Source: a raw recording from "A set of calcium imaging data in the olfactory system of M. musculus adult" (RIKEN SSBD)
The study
In vivo two-photon GCaMP imaging of the adult mouse olfactory system (sensory neuron cell bodies, their axon terminals in glomeruli, and mitral/tufted cells), comparing activity during nasal airflow and during odors at several dilutions.

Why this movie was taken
It is one full-field recording of many in the odor and dilution series. A living, tracheotomized mouse expresses GCaMP3 (brighter when calcium rises) in mitral/tufted cells; the imaged parts are inferred to be dendrites in glomeruli. Odor: anisol 1:100 (dilution inferred from the file name). Artificial sniffing, one cycle per 0.6 s (inferred). Both panels show the same 509 x 509 µm field, 1.99 µm per pixel. Left: fluorescence, lightly smoothed. Right: dF/F against the 48-53 s mean, blurred: black no change, red +30%, yellow +80%, white +150% or more, blue -25%, cyan -50%. 88 frames, 0.429 s apart (3-frame running mean), cover 39.9-77.3 s of an 81 s recording. Stimulus times were not recorded; odor onset at about 55 s is inferred from sampled trials, offset unknown. No motion or bleaching correction; detector offset not subtracted. Sniffs cannot be resolved, and fast flicker or banding may be aliasing.

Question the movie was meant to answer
Does calcium in the mitral/tufted cell structures change around the odor period, and if so where, when and in which direction?

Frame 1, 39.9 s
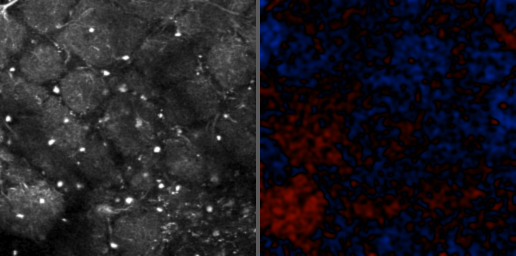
This is the glomerular layer of the olfactory bulb, where sensory axons carrying one receptor type converge on a glomerulus and release glutamate onto the dendritic tufts of mitral and tufted cells. GCaMP3 fills those tufts, so the rounded, finely textured territories roughly 80-120 µm across are probably single glomeruli. The darker gaps between them would hold unlabelled juxtaglomerular cells and vessels, and the thin bright strands look like dendrites entering or skirting the tufts. The compact bright spots could be small somata, dendrites in cross-section or autofluorescent bodies.

In other work, airflow alone can drive these cells, through mechanosensitive sensory neurons and sniff-locked input, while local interneurons inhibit them. Anisol should therefore add excitation in some glomeruli and may suppress others, on top of the activity driven by artificial sniffing.

The system is now well before the inferred odor onset, yet it is not quite uniform. The large, bright glomerulus at one edge of the field sits about 10% above its own later baseline, with a weaker elevation of about 5% in a neighbouring group, while many other glomeruli are a few percent below theirs. This probably reflects spontaneous or airflow-driven fluctuation in mitral/tufted calcium, although a small focal drift could contribute. None of it can be credited to anisol.

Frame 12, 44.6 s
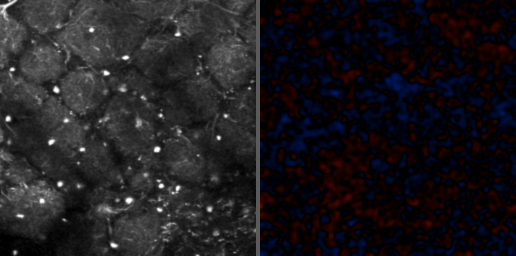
Mitral/tufted calcium keeps fluctuating weakly before the inferred odor onset, and no lasting response has begun. The large, bright glomerulus loses its elevation within about a second, then rises by only a few percent again and again, peaking near 41.4, 42.9 and 44.2 s. Another group of glomeruli, across the field, moves from slightly below baseline to about 5-8% above it, peaking near 43.8 s, then mostly subsides without that rhythm. Because these groups peak at different times while the dendrites and spots keep their shape and position, a steady focal drift or field-wide brightness change is a poor explanation.

The bright glomerulus's peaks are about 1.5 s apart, which is the interval a 0.6 s sniff would appear to have at this frame rate. Its tufts are therefore probably driven by airflow on every sniff, and the three-frame mean would shrink that rhythm about fivefold, so the true modulation may be much larger. Movement locked to airflow is less likely, because the rhythm is confined to particular glomeruli. The irregular swings elsewhere look more like spontaneous input trimmed by local inhibition. Swings of this size set the bar: an anisol response should be larger, or outlast them.

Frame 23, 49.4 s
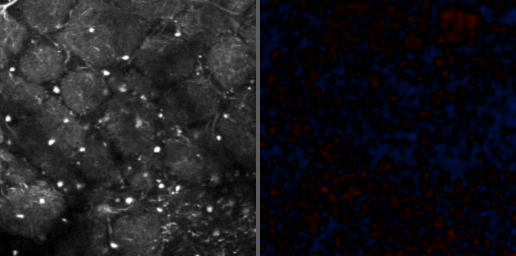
Mitral/tufted tufts are still fluctuating by less than about 10%, one glomerulus, or a few, at a time, and no sustained response has begun before the inferred odor onset. The large, bright glomerulus keeps its regular beat, with small rises near 45.9, 47.4 and 48.9 s, as expected if each sniff drives it and the frame rate slows the apparent rhythm to about 1.5 s. Elsewhere, one round glomerulus rises weakly near 45.1-45.5 s, and a broader set including its neighbours is slightly raised by 46.8 s.

The clearest new event is local: at 48.5 s one glomerulus falls to about 8% below its baseline while the one beside it sits slightly above, and by 49.4 s the first has rebounded to weakly above. The sharp border between these opposite signs fits tufts within a glomerulus sharing receptor-specific input and local inhibition, and argues against focal drift. The dip could be a brief loss of excitatory drive or inhibition by juxtaglomerular cells. This glomerulus does not follow the sniff-like beat, so aliasing is a weaker explanation for it.

The flatter map at 49.4 s is partly expected, because the baseline window has begun.

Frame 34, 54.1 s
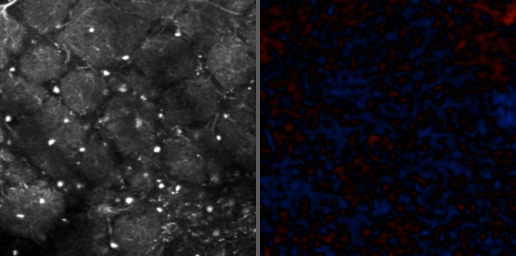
Mitral/tufted tufts are still fluctuating weakly, glomerulus by glomerulus, and no sustained response has begun just before the inferred odor onset. The large, bright glomerulus rises briefly at 51.9 s and is back near baseline by 52.4 s, when a separate group nearby is slightly raised; that group fades in turn. Such staggered peaks again suggest separate inputs to different glomeruli, though aliased sniff-locked activity could look similar.

The small size of these swings is not evidence that the network has quietened, because most of this interval defines the baseline itself. The 54.1 s pattern lies outside that window: one glomerulus at the field's edge falls below baseline, having been slightly above it at 51.9-52.4 s, while tissue a short distance away along the same edge is raised. This could be lost excitatory drive or local inhibition, but it is no larger than earlier swings. Only persistence or growth would make it a candidate anisol response.

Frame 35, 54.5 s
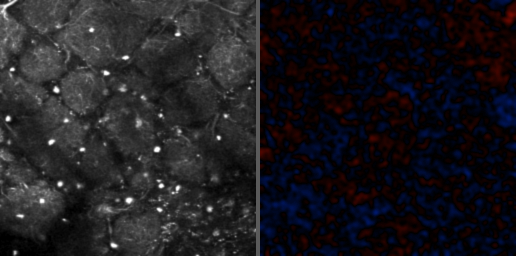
Mitral/tufted tufts still show only weak fluctuations, and no anisol response can be identified yet, just short of the inferred onset. The edge glomerulus that had dipped remains below baseline, and the tissue along the same edge remains mildly raised. This persistence means little, because the running mean makes successive frames share most of their data.

In mid-field, the round glomerulus and its larger neighbour move from mixed or slightly below baseline to patchily above it, while the large, bright glomerulus stays near or slightly below its own. Slightly stronger glutamate release from sensory axons, or briefly relaxed juxtaglomerular inhibition, could raise calcium in the mid-field tufts. The change is no larger than the earlier swings, however, and sniff aliasing or noise could produce it. Because the onset time is itself inferred, an early odor effect cannot be excluded; growth confined to particular glomeruli would be the telling sign.

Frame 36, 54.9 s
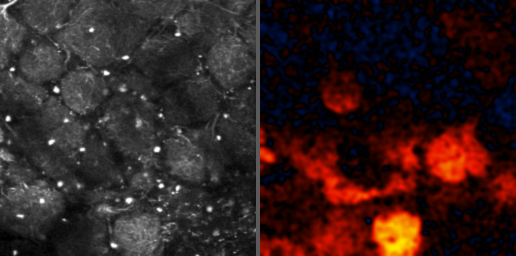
Mitral/tufted tufts in selected glomeruli now depolarize abruptly and take up calcium, the first change far beyond the earlier swings. One round glomerulus at the field's edge goes from near baseline to about 65-70% above it. Another round one reaches about 35%, as do a thin group of tufts between them and a small patch at the opposite edge. The timing matches the inferred onset, so this is probably the first anisol response: sensory axons release glutamate, and calcium probably enters the tufts through NMDA receptors and voltage-gated channels. The sharp borders and stable structure argue against focal drift.

Successive frames differ by only one newly included raw frame, so the running mean probably understates the rise's speed and size.

The large, bright glomerulus has barely changed, so high resting fluorescence does not predict responsiveness. Much of the opposite half of the field stays at or slightly below baseline, but this is not yet evidence of selectivity or inhibition. If lines were scanned sequentially, those glomeruli may have been sampled before the odor took effect; the round mid-field glomerulus, brighter on the side facing the responders, fits that.

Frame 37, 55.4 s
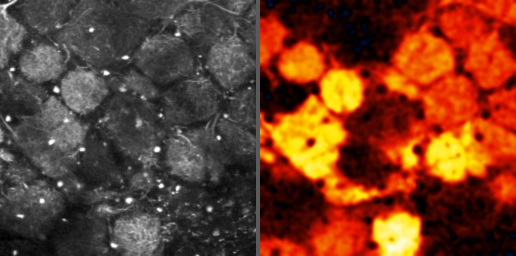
Mitral/tufted tufts across much of the bulb surface are now excited together. The round mid-field glomerulus and the irregular cluster beside it jump to roughly 80-100% above baseline, the strongest edge glomerulus exceeds 100%, and several glomeruli in the opposite half, near baseline one frame ago, reach about 40-70%. Their near-simultaneous rise supports the line-scan explanation for their apparent lateness, so no slow spread between glomeruli is needed.

Selectivity is now clearer. The large, bright glomerulus and a large mid-field neighbour of the round one stay close to baseline beside strong responders. Anisol at this high inferred concentration probably activates many receptor types, graded by affinity and by juxtaglomerular inhibition; the flat glomeruli may lack sensitive receptors or have excitation cancelled by inhibition. No glomerulus shows clear suppression.

The compact bright spots remain as unresponsive holes within active tufts, which favours autofluorescent bodies over responding somata, although detector saturation could also flatten them.

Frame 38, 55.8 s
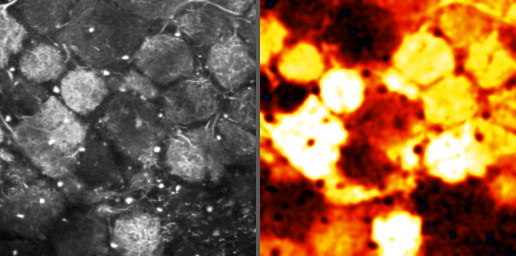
Calcium is still rising in mitral/tufted tufts throughout the responding population, with the ranking largely unchanged. The irregular cluster, its round neighbour, the strongest edge glomerulus and one across the field reach about 150% or more, the display limit; most weaker responders reach about 80-110%. Sensory input has probably recruited nearly all these tufts together. A three-frame mean turns a sudden step into a ramp, so a levelling next would suggest abrupt entry, and further growth continued glutamate drive or build-up over sniffs.

The large mid-field neighbour, which I called flat, is now about 20-35% above baseline: it may be weakly driven, or pick up out-of-focus light from active tufts. Blur alone is less convincing, because the patch beside it stays near baseline although it borders the cluster. The large, bright glomerulus also remains mostly flat, with no clear suppression.

A thin process beside the round glomerulus has also brightened, so calcium may be rising in dendrites outside the tufts.

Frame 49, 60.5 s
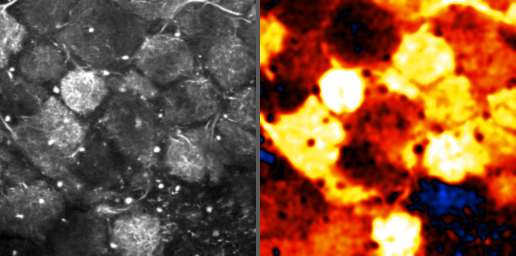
Mitral/tufted responses level off by 56.2-56.7 s, as expected if sensory input switched on abruptly, and then diverge, so glomeruli now differ in time course as well as strength. The small round glomerulus near the irregular cluster is the most transient: it peaks near 140% above baseline at 56.2 s, falls to about 45% by 57.5 s and to about 20% by 60 s, while the round mid-field one stays at the display limit. The cluster declines gradually, and two upper-edge glomeruli lose much of their response only after 58 s. Odor offset alone would not easily explain such staggered declines. Receptor adaptation, presynaptic inhibition of sensory terminals and juxtaglomerular inhibition are likely contributors; in a mouse study, weaker glomerular responses after a 30 s odor were traced mainly to adaptation in the sensory neurons themselves (PMC4585128).

The large, bright glomerulus, flat at 55.8 s, rises late and weakly to nearly 30% at 57.1 s, then fades by half.

Sustained suppression now appears: a dim, punctate area bordering strong responders drops below baseline by 56.7 s, reaching roughly -10 to -15%, and remains low. A small edge patch switches from about 70% above baseline to below it by 57.1-57.5 s. Lateral inhibition is plausible, but activity-driven vessel dilation absorbing light, or slight tissue movement, could also dim these areas.

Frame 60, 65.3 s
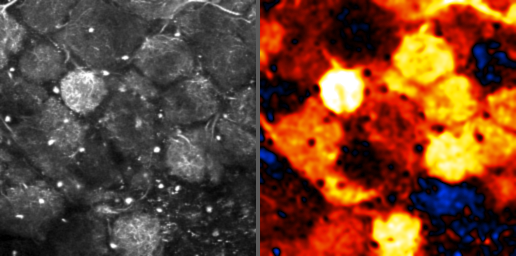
Mitral/tufted tufts in one upper-edge glomerulus now lose their whole odor response while their neighbours stay strongly active. This glomerulus falls from about 40% above baseline at 60.5 s to 17% at 62.3 s and reaches baseline near 64 s, with scattered patches about 5-10% below it by 64.4-65.3 s. The loss stays inside the glomerulus, so focal drift or vessel dilation is a weaker explanation. Sensory input probably weakened, and the patches below baseline hint that juxtaglomerular or presynaptic inhibition is beginning to outweigh it, cutting into the airflow-driven or spontaneous calcium that forms the baseline.

The irregular cluster decays from about 105% to 50%, over several seconds. GCaMP3 typically decays within about a second, so its excitatory drive is probably waning. Its round neighbour stays near the display limit, which hides a modest decline visible in its raw fluorescence, and another round glomerulus eases from about 105% to 85%. This divergence still argues against a simple shared odor offset. The earlier suppressed area next to the strong responders stays low.

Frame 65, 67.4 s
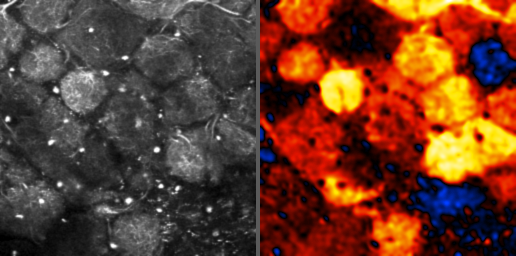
Mitral/tufted tufts now change abruptly and in opposite directions, probably because anisol delivery has ended. At 67.4 s the round glomerulus that had been near the display limit falls from about 135% to 95%, and the irregular cluster from about 40% to 25%. The responder at the opposite edge was already declining, from about 110% at 65.7 s to 80% at 67.0 s, and now drops to about 55%. In the same frame the small round glomerulus beside the first rises from about 25% to 50%, two upper-edge ones brighten, one of them from about 35% to 75%, and one next to a persistent responder climbs to about 85%. Opposite signs with fixed structure argue against drift; the shared timing points to a common stimulus change.

The small round glomerulus had faded within seconds of onset. Its sensory neurons may have entered depolarization block at high concentration and resumed firing as odor cleared. Release from inhibition is as plausible: in awake mice nearly half of mitral/tufted glomeruli respond less to stronger odor, a pattern that inhibition explains in a model (PMC11908152). The glomerulus that lost its response has now sunk gradually to about -10% across nearly its whole extent, so its inhibition, or lost drive, is not cut short by the step.

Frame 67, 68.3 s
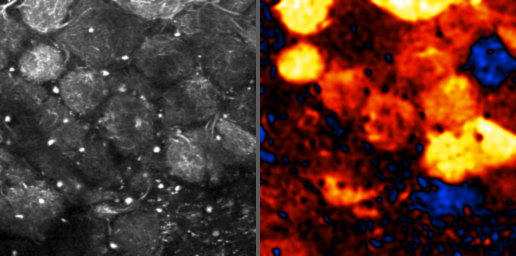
Mitral/tufted tufts split further into falling, rising and holding groups, which strengthens the case that anisol delivery has ended. The once-saturated round glomerulus drops from about 95% to 35%, while the irregular cluster and the responder at the opposite edge return nearly to baseline. These falls take about a second, so most sensory drive to those tufts has probably stopped, leaving calcium extrusion and GCaMP3 unbinding to set the decay.

Meanwhile, the small round glomerulus climbs from about 50% to 100%, and two upper-edge glomeruli reach over 100%, one of them from about 40%. The small one thus regains much, but not all, of the roughly 140% it reached at odor onset. This fits sensitive sensory neurons leaving depolarization block as concentration falls, although release from inhibition could do the same; some mouse mitral/tufted cells are known to respond to falling odor concentration (PMC6397952). The suppressed glomerulus, at about -10%, has not rebounded, which argues against a general loss of inhibition.

Of the adjoining pair beside the suppressed area, one eases to about 90% and the other rises to about 110%, perhaps because high-affinity receptors still respond to residual odor.

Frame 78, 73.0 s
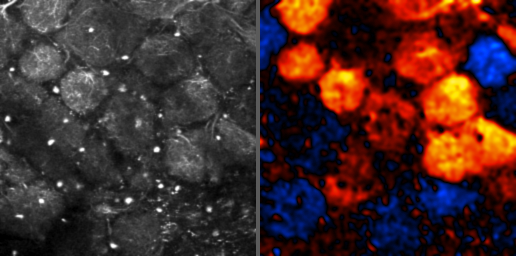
Mitral/tufted tufts now settle into slower, glomerulus-specific after-responses instead of returning together to baseline. The once-saturated round glomerulus stays near 30-35% until 69.6 s, then rises to about 50% by 70.0-70.4 s and holds there. Residual odor may still drive its axons, or excitation may rebound as local inhibition relaxes; in two repeat trials on this field the same glomerulus stays below about 20%, so this after-response is not a fixed part of the odor response. The small round glomerulus does the reverse, falling from about 100% to 57% by 70.0 s, so its offset surge was transient. Its upper-edge neighbour declines later, and the adjoining pair fades slowly.

Suppression also widens. The large, bright edge glomerulus slips gradually from about 10% above baseline to 7% below it, several other patches go weakly negative, and the suppressed upper-edge glomerulus doubles its deficit, from about -10% to -20%. Slow inhibition or reduced baseline input could explain this. Bleaching is unlikely to matter, because a large glomerulus that never responded stays within about 5% of baseline; slight defocus may contribute, although the glomerulus-shaped borders make it unlikely as the whole cause.

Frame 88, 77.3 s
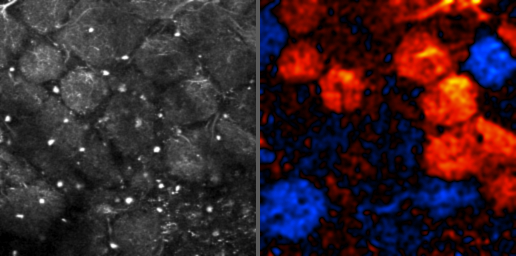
Mitral/tufted excitation is now waning through most of the responding population, while suppression persists or deepens. The adjoining pair fades from about 60% above baseline to 30-35%, and an upper-edge glomerulus from about 55% to 15%. Two round glomeruli instead drop mainly between 74.3 and 75.2 s, from about 40% to 20%, then partly recover. Another holds near 30-35%, and the weakly raised mid-field glomerulus returns to baseline or slightly below. These unequal, slow declines are probably set by waning sensory drive, perhaps from clearing residual odor, and by local inhibition, rather than by GCaMP3 kinetics alone.

The large, bright edge glomerulus deepens from about -7% to -17%, and the upper-edge one holds at about -20%. Suppression that grows as neighbours' excitation fades is not simple moment-by-moment lateral inhibition; lasting inhibition or lost baseline drive fits better. Its confinement to whole glomeruli argues against bleaching, and two repeat trials on this field end with the same glomeruli about 20-25% below baseline.

Calcium thus changes in both directions, glomerulus by glomerulus, and has not fully recovered by this final frame.

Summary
Sensory axons carrying one receptor type converge on a glomerulus and excite mitral/tufted tufts, while juxtaglomerular cells inhibit both axon terminals and tufts. From 39.9 to 54.5 s, calcium fluctuated weakly in one or a few glomeruli at a time, with swings of about 10% or less. The large, bright glomerulus did so about every 1.5 s, as aliased sniffing should, so airflow probably drives it; other swings were irregular.

At 54.9 s calcium rose abruptly in selected glomeruli, and responses levelled off by 56.2-56.7 s, most glomeruli being excited and several at the display limit. The large, bright one rose only late and weakly, to nearly 30%. The glomeruli then diverged: some faded within seconds, others persisted, and one lost its response by about 64 s and then sank below baseline.

Around 67.4-68.3 s, about 12.5 s after onset, rapid falls in some glomeruli coincided with rises in others, probably as anisol delivery ended. The remaining responses waned unequally. By 77.3 s several glomeruli were still above baseline, while the large, bright one and the reversed one sat near -17 and -21%.

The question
Yes, calcium changes around the inferred odor period. The movie answers clearly where, when and in which direction in this field, but only partly whether anisol caused it. The frames from 54.9 to 56.2 s show widespread excitation far above the earlier swings. Frames at 67.4, 73.0 and 77.3 s show sustained decreases in particular glomeruli, and 67.4-68.3 s shows the opposing late changes.

Two repeat trials on the same field show onset and the late step at nearly the same times, closely matching excited glomeruli, and the same suppressed ones at the end, so the pattern is tied to the stimulus schedule. The sharp glomerular borders, movement of less than about 1 µm and a steady unresponsive glomerulus make drift or bleaching unlikely main causes. However, stimulus times were not recorded, and without an odor-free control these trials cannot separate odor effects from delivery artefacts. The decreases do not prove synaptic inhibition, and display saturation hides the strongest responses.

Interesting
First, the small round glomerulus reached about 140% at onset, faded within seconds, then surged again to about 100% at 67.4-68.3 s, and did much the same, more weakly, in both repeats. Its sensory neurons may enter depolarization block at high concentration and recover as odor clears. Release from inhibition could look the same: nearly half of mitral/tufted glomeruli in awake mice respond less to stronger odor, which a model explains by inhibition (PMC11908152). The surge is clear, the mechanism uncertain. Imaging the axon terminals across dilutions, with measured odor timing, would separate these.

Second, one upper-edge glomerulus passed from excitation to suppression, which doubled from about -10% at 67.4 s to -20% by 73 s. In the repeats it reversed later, nearer the late step, so the fade varies while the after-suppression recurs. Lasting inhibition or lost baseline drive could keep these outputs quiet after an odor. I am confident in the reversal, less so in its cause. Longer recovery, terminal imaging and local GABA-receptor block would help.

Third, at 77.3 s calcium is uneven within some excited glomeruli, and thin processes at the upper edge stay about 35% above baseline beside tissue near 5%. Different mitral and tufted cells sharing a glomerulus may recover at different rates, but overlapping dendrites could explain it. Confidence is low; sparse labelling and volumetric imaging would test it.

